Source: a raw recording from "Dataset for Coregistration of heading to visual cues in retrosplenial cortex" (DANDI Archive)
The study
The authors ask how retrosplenial cortex aligns the sense of heading with visual landmarks. Awake mice are head-fixed under a two-photon microscope inside an air-floated circular chamber with cues on its wall. A motor turns the chamber and the mouse walks with the floor, so heading relative to the cues changes while the head stays still.

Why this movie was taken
It is one of many recordings, from a session in which wall cues were swapped between recordings; which cues were present and whether lights were on are not recorded. Female mouse SKKS089 (TITL-GCaMP6s, Slc17a7-Cre) expresses GCaMP6s in excitatory neurons; cell bodies and neuropil brighten when neurons fire. One fluorescence panel, 2.18 µm per pixel (about 830 µm across), 920 nm excitation. It is an excerpt of 180 frames, 0 to 53.7 s, about 0.3 s apart. The chamber is still until 3.8 s, then turns from 3.9 s at about 21 degrees/s; full turns end at 21.6 and 38.8 s. Starting heading is -101 degrees. Three raw frames are averaged per frame, pixels binned 2x2 and lightly smoothed, contrast fixed; motion and bleaching are uncorrected, so brief events and fine detail are blurred. Orientation may be rotated or mirrored. It was not chosen for its content and may be uneventful.

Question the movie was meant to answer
Does fluorescence of individual cells or neuropil vary with chamber movement or heading, and if so, when and where?

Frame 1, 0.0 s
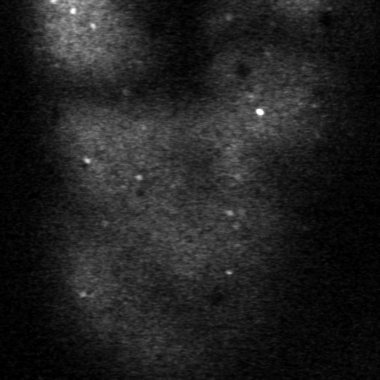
Excitatory neurons of the mouse retrosplenial cortex fill this field, embedded in neuropil, the mesh of their dendrites and axons mixed with axons from other labelled neurons. Each spike lets calcium in through voltage-gated channels; GCaMP6s binds it and brightens, then fades over a second or more, so the signal is a slow, smoothed trace of firing. Retrosplenial cortex is known to receive visual input as well as head-direction signals from anterior thalamus, and some of its cells fire at preferred headings. The rotation will probe this: a heading-tuned cell should brighten once per turn at the same angle, about every 17 s, whereas a cell driven by movement or arousal should change at onset or stay raised.

For now the chamber is still, at -101 degrees. Activity looks sparse: about ten compact, soma-sized spots stand out, one far brighter than the rest, over dim, uneven neuropil. The dark bands and small round holes are probably blood vessels, those at the surface shadowing tissue below, so patch brightness need not reflect local activity. A single frame cannot tell whether the bright cells are firing or are persistently bright from high indicator expression or poor health; their changes over time will decide.

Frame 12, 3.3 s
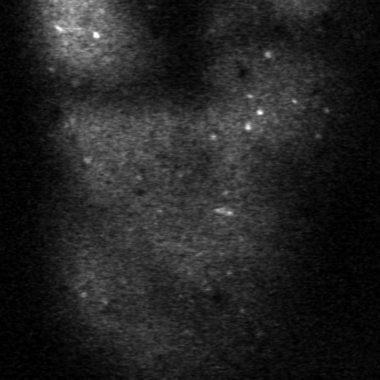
A different set of excitatory neurons is now bright, although the chamber has not yet turned, so neither rotation nor a change of heading can explain the switch. Beside the brightest cell, a neighbour emerges by 1.2 s and strengthens through 3.3 s. Other spots nearby join it, one only in the last second. Meanwhile three cells elsewhere fade gradually over two to three seconds, as calcium is pumped out and GCaMP6s releases it. The brightest cell also shrinks and dims, so its signal is not purely fixed high expression. The surrounding neuropil climbs slowly, by about 8%, so a mild shared rise in drive may underlie the switch, though it cannot explain why some cells fall.

Ongoing firing tied to posture, walking or arousal could produce this turnover. A small depth shift could also replace one set of cells with another: thin streaks, probably dendrites, appear in the brightest patch and lengthen beside a cell near the field's centre. The vessel holes stay nearly in place, which rules out large sideways motion but not a depth shift.

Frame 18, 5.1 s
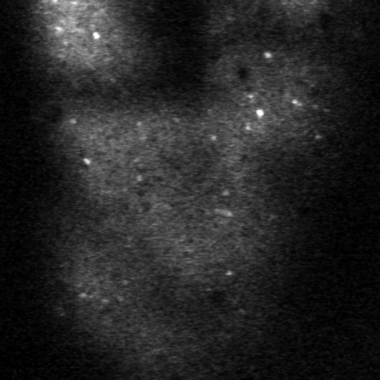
Several excitatory neurons raise their firing within about a second of the chamber starting to turn, while others fall silent, so the onset does not drive the population uniformly. The strongest cell loses about a third of its signal between 3.0 and 3.9 s, as the turn begins, then regains it by 5.1 s, and two others in its cluster also rise from about 4.5 s. Its close neighbour instead peaks at 3.3 to 3.6 s and fades once rotation starts. A cell on the opposite side of the field was already brightening by 3.6 s, so rotation cannot have started that response.

Neuropil rises with the majority, about 11% between 2.7 and 5.1 s, but its climb also begins before the chamber moves. That points to alerting, bracing or walking, or to a change in imaging depth, at least as much as to motion or visual flow. The late risers could also reflect the roughly 25 degrees of new heading; only a return at this angle near 22 s would favour that. The elongated structure near the centre and the streak in the brightest patch both dim, so some changes may still be small depth shifts.

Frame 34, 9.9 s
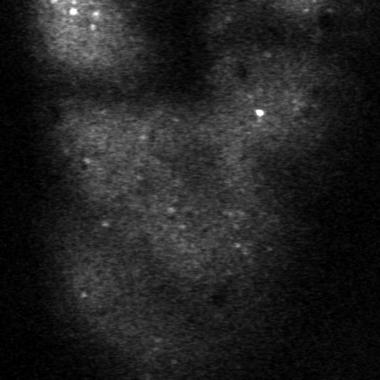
Retrosplenial excitatory neurons hand activity from one small group to another while rotation continues at a constant speed, so a sustained motion signal alone does not easily explain the sequence. In the brightest patch, the cell prominent at 5.1 s fades over the next two seconds, while a neighbour emerges by 7.5 s and remains strong at 9.9 s. In the central tissue, one cell brightens by about 6.0 s and fades after 7.5 s; another lasts until about 8.4 s. Two more then emerge, strongest around 8.4 to 9.0 s.

Behind this turnover, neuropil stays about 10% above its still-chamber level until 9 s, then loses that rise by 9.9 s while most bright cells dim. A shared drive that relaxes after the first quarter turn, such as arousal or walking, would fit, because the rotation itself does not change then; a depth shift would also lower both.

The strongest cell stays bright across roughly 100 degrees while its neighbours dim, suggesting prolonged firing or a high baseline rather than narrow heading tuning, though it sits at the display ceiling, which hides smaller changes. The staggered responses could reflect heading, passing cues or changing gait; heading or cue tuning predicts their return around 25 to 27 s.

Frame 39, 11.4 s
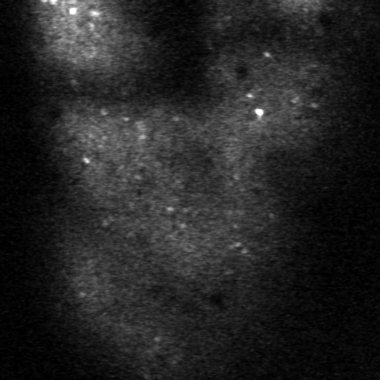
Excitatory neurons in separate parts of the field become active almost together, about 140 degrees into the turn, a more coordinated change than the earlier staggered hand-offs. Around the strongest cell, two neighbours brighten by 10.5 s and fainter ones join them. By 10.8 s a cell at the margin of the central tissue, almost lost at 10.2 s, is bright and stays so through 11.4 s, while another nearby peaks around 10.8 to 11.1 s. Neuropil rises with them, by about 14% between 10.2 and 11.4 s, rebounding from a low point, and more than half of the active cells gain while only two fall.

A rise this widespread suggests input shared across the field: a step or arousal change, a landmark entering view, or a heading signal; constant rotation alone does not explain its timing. Heading or cue tuning predicts the same group again near 28 s. Movement in depth remains possible, because it too could change cells and neuropil together. The strongest cell stays bright across another 30 degrees, further weakening narrow tuning.

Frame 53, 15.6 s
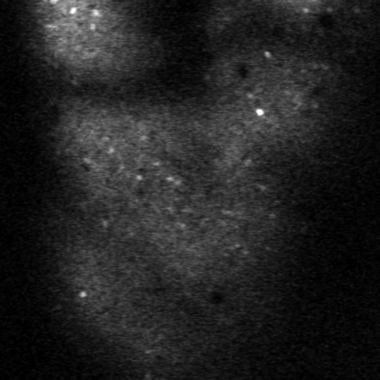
Excitatory neurons in the central tissue pass activity through another series of small groups as the chamber turns from about 155 to 245 degrees past its start. The marginal cell recruited near 10.8 s loses much of its signal by 12.0 s, as expected when firing stops and GCaMP6s releases calcium. Two interior cells strengthen by 13.5 to 13.8 s. Several others join by 14.1 s, and a partly different set is brightest at 15.0 s; most then fade, leaving an adjacent pair prominent at 15.6 s. An isolated cell farther away instead builds over about two seconds and stays bright, consistent with sustained firing.

The sequence rides on a slower shared wave: neuropil climbs about 10% from 12.9 to 14.1 s and loses it by 15.6 s. The strongest cell's neighbour fades by 12.0 s, returns at 13.5 to 14.1 s on that wave, then fades again. Two peaks within one turn, each during a field-wide upswing, argue against a single heading field and fit shared drive, gait or a depth shift better, with separate cues still possible. If heading or cues drive the central sequence, it should recur around 31 to 32 s.

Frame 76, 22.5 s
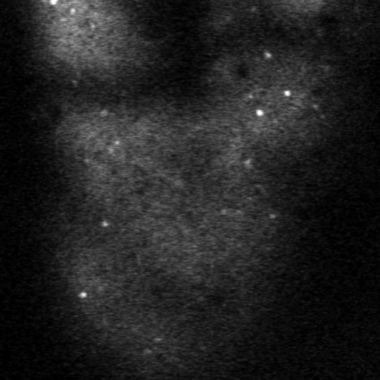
Excitatory neurons hand activity from the central tissue to the cluster around the strongest cell as the chamber completes its first turn. The central pair is brightest near 18.0 s, then fades over several seconds, outlasting normal GCaMP6s decay and suggesting firing tapers rather than stops abruptly. A nearby cell, strong from 18.0 to about 20 s, dims as its neighbour appears by 22.5 s. Meanwhile a cell beside the strongest one, dim at 19.2 s, quadruples its signal within about a second and is intense from 20.4 s, roughly 335 degrees past the start.

That rise falls near the starting heading, so heading or a cue could drive it; a return around 37 to 40 s would support this. Heading now matches about 5 s, yet most cells bright then are dark at 22.2 s: the leading cell of the brightest patch, several in the strongest cell's cluster and several in the central tissue are all missing. This weakens heading as the cause of the responses that followed onset.

The strongest cell remains bright through the full turn and the isolated distant cell through this interval, arguing against narrow tuning. Neuropil sits near its low level, within about 5%, with no rise that marks the return to the starting heading.

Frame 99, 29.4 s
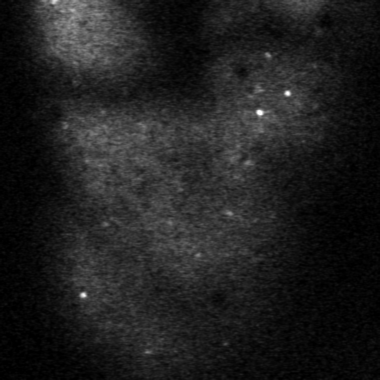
Excitatory neurons in the central tissue quieten as the second turn carries heading from about 20 to 165 degrees past the start, without a clear repeat of the first turn's sequence. An adjacent pair strengthens through 23.7 to 24.9 s, then fades by 27.0 s, as expected when firing stops. Only dim spots follow, and no group comparable to the coordinated recruitment of 10.8 s stands out near 28 s: the marginal cell and the strongest cell's neighbour that led it reach only about half their earlier signal. This weakens a heading or fixed-cue explanation for it.

The cell that appeared around 20 s stays intense beside the strongest one through 29.4 s, so its rise near the starting heading was not a narrow heading response; prolonged firing fits better. Another neighbour peaks at 23.7 s, weakens by 25.8 s and returns at 27.0 s. The strongest cell also dips at 25.8 s and recovers, while neuropil is slightly low, so shared drive or a small depth change may shape this turnover. Neuropil otherwise varies by only a few percent until a drop of about 10% at 28.8 to 29.4 s; nothing in it follows heading.

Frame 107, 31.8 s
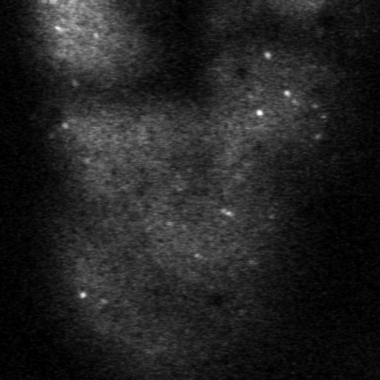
Excitatory neurons in several separate areas are recruited within about a second, ending the quiet spell as the chamber turns from about 165 to 215 degrees past its start. A cell at the margin of the central tissue doubles its signal by 30.0 s and stays visible. A few small cells at the outer margin of the strongest cell's cluster emerge from 30.3 to 30.9 s, while another cell there brightens steadily. In the brightest patch, one cell appears by 30.6 to 30.9 s and strengthens, joined by a second by 31.8 s. Recruitment is selective: other cells fade, and neuropil stays near its lowest level until it turns upward at 31.8 s.

A landmark or heading input reaching particular cells could do this; because the background stays low, a general surge of arousal is less likely here.

The predicted central repeat fails. The adjacent pair that was prominent at 15.6 s stays dark, and the interior cells of 13.5 to 15.0 s are mostly dim. The central cell that now brightens lies elsewhere, in the elongated structure that was lit before and just after the turn began. The strongest and isolated distant cells remain bright.

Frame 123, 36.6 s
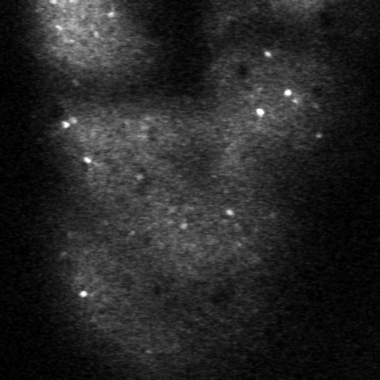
Excitatory neurons across the field are swept up in two shared surges as the chamber turns from about 215 to 315 degrees past its start. In the first, neuropil rises about 12% by 32.4 s as several dim cells in the central tissue's interior appear; both subside by 34.2 s, consistent with short bursts followed by calcium clearance. The second is sharper: between 36.0 and 36.6 s neuropil climbs about 16% and most active cells brighten, just as the tissue jolts by about 1.3 µm. The mouse probably stepped or braced, so arousal or walking could supply a common drive, although a change in depth would also alter many cells at once.

Marginal cells take over between the surges. One strengthens by 33.3 s, dips, then is intense from about 35.4 s, with a close neighbour joining by 36.6 s. Another, faint at 32.7 s and then lost, returns at 35.4 s and is strong within about a second.

A central cell more than doubles its signal within 0.3 s at 34.2 s, while neuropil is low, and persists, so this is its own burst. It belongs to the elongated structure lit at the start, not to the pair active at 16 to 19 s, which stays dark at this matching heading; that removes the apparent repeat. The strongest cell, its neighbour and the isolated distant cell stay bright.

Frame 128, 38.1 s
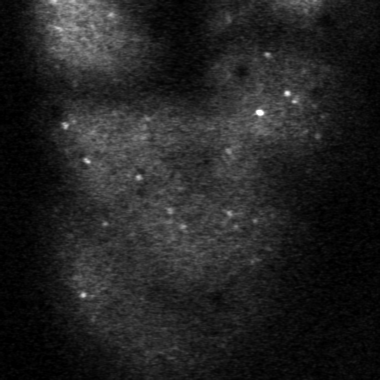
Excitatory neurons across the field lose signal after the surge at 36.6 s, while a few inside the central tissue gain, as the chamber nears the end of its second turn, about 315 to 345 degrees past its start. One interior cell, faint at 36.6 s, strengthens by 37.2 s and outlasts the rest. A second appears by 36.9 s and a dimmer third by 37.2 s, while two others flicker on and off. The marginal pair's weaker member dims first; its partner and the other marginal cell fade later, at a pace compatible with reduced firing and GCaMP6s decay.

Neuropil peaks at 36.9 s and falls about 12% by 38.1 s, when the isolated distant cell and spots in the brightest patch have also dimmed. The tissue settles back by about 1.7 µm between 36.6 and 37.2 s, but the dimming continues for almost another second, so a shared fall in drive fits at least as well as a depth shift. The strongest cell stays bright. Its neighbour, predicted to rise near this heading, was already bright and now weakens, further weakening a heading explanation.

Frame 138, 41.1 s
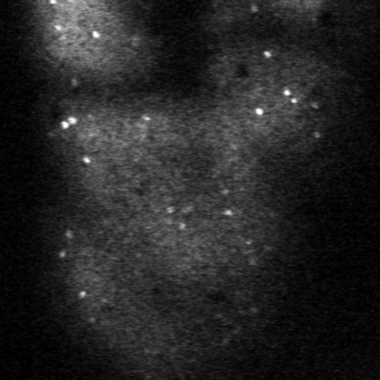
Excitatory neurons across most of the field recover together as the chamber begins its third turn, from about 345 to 45 degrees past its start. Neuropil bottoms at 38.7 s, then climbs about 17% by 41.1 s, and roughly three quarters of the active cells rise with it. The marginal pair dims further by 38.7 s, then one member is intense by about 40 s, and its partner follows by 41.1 s. The other marginal cell dips and recovers too. Two activations within about six seconds, over 100 degrees apart, argue against a single heading field and suggest bursts of shared drive or movement in depth.

In the brightest patch, a cell appears by 39.0 s and is strong by about 40 s. It lies at the site of the cell prominent at 5.1 s, at a similar heading, but that site was dark near 22 s, so heading tuning is unproven. One interior cell fades by 39.6 s; another brightens and persists, while two dim and partly return.

The last step of the recovery, at 40.8 to 41.1 s, comes with another tissue jolt of about 1.3 µm, so a step or postural adjustment with rising arousal is plausible, and a transient depth change cannot be excluded. The strongest cell stays bright; its neighbour dips and recovers.

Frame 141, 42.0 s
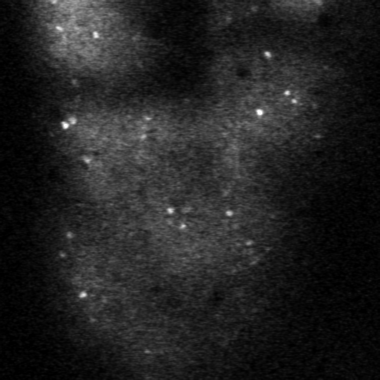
Excitatory neurons at the margin of the central tissue lose signal again while interior ones gain, as the chamber turns from about 50 to 70 degrees into its third turn. One interior cell, weak and streaked at 41.1 s, becomes compact and bright by 41.4 s and holds; its neighbour strengthens slightly, and a faint cell nearer the margin emerges by 41.7 s. Meanwhile the adjacent pair's recently recovered partner and the other marginal cell dim from 41.7 s, and spots in the brightest patch and outer cluster weaken.

These losses are part of a field-wide ebb: neuropil falls about 10% from 41.4 to 42.0 s. The marginal cell loses about a third of its signal in 0.6 s, a rate that ordinary GCaMP6s decay can produce once firing stops (half-decay about 0.4 to 1.8 s in cortex, PMC4177405). A shared drop in drive is therefore sufficient, but the cell also changes shape as it fades and a thin vertical streak, perhaps a dendrite, appears by 42.0 s, so a small depth shift may add to it. Neither requires heading. The strongest cell and isolated distant cell stay bright.

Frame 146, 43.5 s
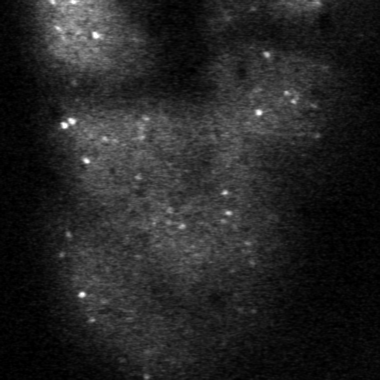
Excitatory neurons at the margin of the central tissue regain signal while an interior cell loses it, as the chamber turns from about 65 to 100 degrees into its third turn. The interior cell that was bright at 42.0 s fades by 42.6 s. The other marginal cell and the adjacent pair's dim partner then recover together, mostly between 42.9 and 43.5 s. Over the same period a spot in the brightest patch and the isolated distant cell strengthen, a new interior cell emerges from 42.9 s, and fainter cells join by 43.5 s. Neuropil rises with them, by about 12% from 42.3 s.

The recovery starts as the tissue jolts by about 3 µm at 42.9 s, the largest movement so far, so the mouse probably stepped or braced. The tissue is back in place by 43.5 s while cells and neuropil are still bright, which favours a burst of drive, through walking or arousal, over displacement alone; a lasting depth change could still contribute, and the vertical streak of 42.0 s has gone.

The marginal cells have now dipped and recovered twice in about six seconds. Heading tuning would not predict such rapid repeats. The strongest cell stays bright, while two cluster neighbours dim.

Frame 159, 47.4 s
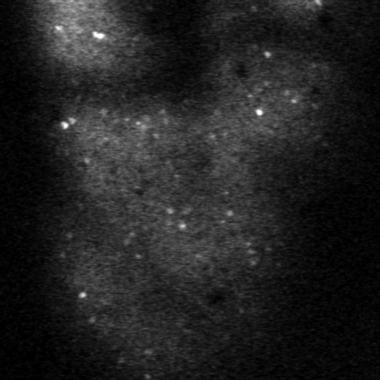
Excitatory neurons inside the central tissue replace those that had just recovered, as the chamber turns from about 100 to 180 degrees into its third turn. One interior cell loses almost half of its signal by 44.1 to 44.7 s, while the single marginal cell fades more slowly and is faint by 46.2 s, a pace compatible with reduced firing and calcium clearance. Another interior cell peaks near 45.6 s, and its neighbour near 46.8 s. A third appears by 44.4 s, peaks at 46.2 s and is mostly gone by 47.4 s, resembling a burst lasting about two seconds. In the brightest patch, a second cell is bright beside the leading one by about 44 s and persists.

This is a busy period: neuropil stays high from 43.8 s, with peaks near 44 and 46.5 s, then falls about 13% by 47.4 s as the adjacent pair's partner and the isolated distant cell dim. Waves a few seconds apart during steady rotation suggest fluctuating arousal or gait, or movement in depth, rather than heading.

No group comparable to that of 10.8 s forms near 45 to 46 s: the marginal cell is fading and the strongest cell's neighbour is dark. This second failed return further weakens heading or fixed-cue tuning.

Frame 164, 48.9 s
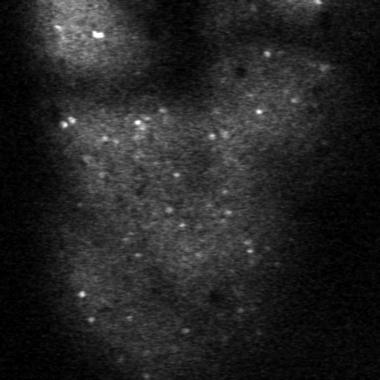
Excitatory neurons across the central tissue are recruited one after another as the chamber turns from about 180 to 210 degrees into its third turn, while the interior cells that led before decline. Near the tissue's edge, one cell appears by 48.0 s and another strengthens by 48.3 s. A third, barely visible at 48.3 s, is bright by 48.6 s, and a fourth climbs sharply at 48.9 s. The adjacent pair's partner recovers, and faint distant cells also emerge. The main interior cell fades over about a second, compatible with reduced firing and calcium clearance.

This heading matches the scattered recruitment of 30.3 to 31.8 s, but the cells differ: the outer cluster cells that appeared then stay dark, so a landmark or heading input does not visibly recur. Neuropil rises about 8% from 47.4 s and the tissue shifts by about 1 µm at 48.9 s, so stepping or arousal may supply part of the drive. The staggered onsets, with about a quarter of active cells falling, do not suit a single jump in depth, though gradual drift is possible. In the brightest patch, two adjacent cells are both bright and merge into one elongated spot. The strongest cell dims.

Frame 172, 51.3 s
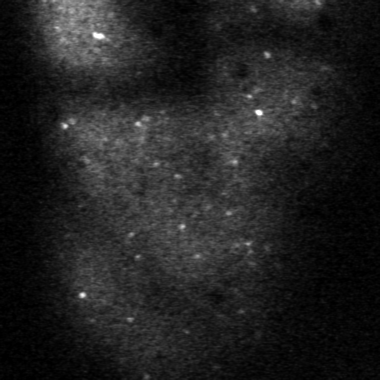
Excitatory neurons recruited just before 48.9 s begin to weaken, while the strongest cell recovers its brightness and other central cells take their place, as the chamber turns from about 210 to 260 degrees into its third turn. Near the tissue's edge, several cells lose a third to a half of their signal by about 50.1 s, compatible with short bursts followed by calcium clearance; the brightest of them holds until about 51 s. The strongest cell, reduced at 49.2 s, brightens by 49.8 s and stays high, and a neighbour becomes distinct by 51.0 s. Deeper in the central tissue, one cell peaks at 50.4 s then dims, another strengthens from 50.4 to 51.0 s, and a third appears by 51.0 s and persists.

Neuropil crests at 49.5 s and falls about 12% by 51.3 s, so the shared level of drive, or the depth imaged, is changing under this hand-over. Brief interior activity also followed 31.8 s at similar headings, but mostly in other cells, so heading or cue tuning gains no support. The isolated distant cell stays bright.

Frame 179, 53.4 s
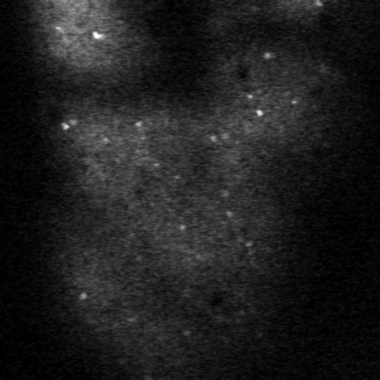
Excitatory neurons across the field quieten together as the chamber turns from about 260 to 305 degrees into its third turn. Four or five cells deep in the central tissue fade over one to two seconds, compatible with falling firing and calcium clearance. Another peaks near 51.9 to 52.2 s, then dims. The strongest cell loses about a third of its signal from 51.0 s and the isolated distant cell more than half. Activity does not stop everywhere: toward the strongest cell, one of two adjacent cells strengthens by 52.8 s and persists, and the marginal pair stays bright.

Neuropil falls about 16% to its lowest level of the movie. The tissue also shifts by about 2 µm near 52 s and its fine texture then matches the movie's average least well, so movement in depth is a strong rival to a shared drop in drive. The central pair of 17 to 18 s is dark at this matching heading, as it was at 34 to 35 s, so it shows no tuning.

Over nearly three turns, individual cells varied strongly, but no response recurred convincingly at one heading, and the swings in neuropil did not follow rotation or heading consistently. Heading tuning is neither shown nor excluded here.

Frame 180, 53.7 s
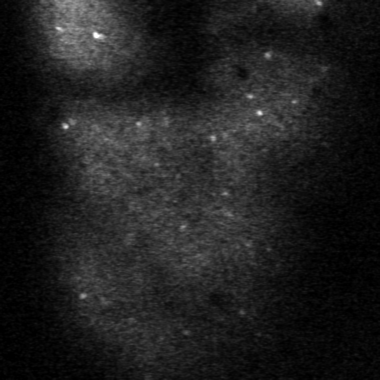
Little firing change can be resolved in this last 0.3 s, about 6 degrees of further rotation. A few cells keep losing signal: the partner of one bright central cell nearly merges into the neuropil, and another interior cell blurs from a compact soma into a faint streak. Losses of a fifth to a third in 0.3 s are at the fast end of what GCaMP6s decay allows, so cells already falling silent could produce them, but the change in shape points to a small depth movement as well. One interior cell instead becomes slightly more distinct, which also fits a shifted plane.

The strongest and isolated distant cells go on fading slowly, the brighter marginal cell holds, and neuropil recovers by about 4% rather than falling further, so the general decline may be ending. The excerpt stops before the third turn is complete, so this interval adds no evidence for heading tuning.

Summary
Excitatory neurons in mouse retrosplenial cortex, which is known to combine visual input with head-direction signals, fired sparsely here. GCaMP6s reports this as a slow, smoothed calcium trace. Activity was already changing hands before the chamber moved (0 to 3.3 s). After rotation began at 3.9 s, some cells brightened and others faded (5.1 s). Small groups, mostly in the central tissue, then succeeded one another, with a quiet spell around 27 to 29 s and more cells active after 42 s. Some cells stayed active much longer: a neighbour of the strongest cell was bright from about 20 to 42 s, and one marginal cell from 33 s to the end, joined by its partner from about 36 s. Neuropil was not constant. It rose and fell by 10 to 19% over one to a few seconds, across the whole field, and most active cells moved with it (peaks near 5, 14, 32, 37, 41, 44 and 49 s). Four of these rises, at 36.6, 41.1, 42.9 and 48.9 s, came with tissue jolts of about 1 to 3 µm, so the mouse probably stepped or braced.

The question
The movie answers it partly. Individual cells and neuropil clearly vary, but not demonstrably with heading. None of about 150 active spots repeated its profile at the same heading in all three passes, although simulated tuned cells placed in the same recording were usually detected. The group at 10.8 s failed to return near 28 s or 45 to 46 s, and the central pair of 16 to 19 s stayed dark one and two turns later. Mouse retrosplenial cortex can hold about 12% heading cells (PMC10932540), so some may be hidden by slow change and short sampling. For movement, neuropil was about 8% higher in the seconds after onset, but the rise began before the turn, and recordings from two mice, one of them this mouse, showed no consistent onset rise. The turning chamber leaves the head still, so the vestibular input that dominates angular-velocity signals in this area (PMC8823706) is missing. Fewer than three turns, with uncorrected motion, cannot exclude tuning.

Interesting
1. Cells and neuropil swell and fade together. Brightness outlasts the jolts by about a second, and cells change proportionally more than neuropil, which suggests shared drive from walking or arousal. Movement in depth is the main rival; blood-flow shadowing is less likely, since activity-independent GFP at movement onset changed by only about 1% in visual cortex (PMC12119086). The waves are sure, their cause unsure. Track gait and pupil, and image a red structural marker.

2. Active sets resemble each other by time, not heading. Similarity falls to nothing within about 10 s and does not recover one turn later; 47.4 and 53.7 s, about 130 degrees apart, share far more than 36.6 and 53.7 s, at nearly the same heading. This could be slow change in network state or depth drift. The pattern is fairly sure, the cause unsure. Register to a z-stack and compare across many turns.

3. Several cells stay bright for longer than a full turn, far outlasting GCaMP6s decay. They could fire persistently, signal arousal, or carry excess indicator; the strongest is at the display ceiling, which hides its fluctuations. The persistence is fairly sure, the meaning unsure. Check for nuclear GCaMP filling, and record electrically from such cells.

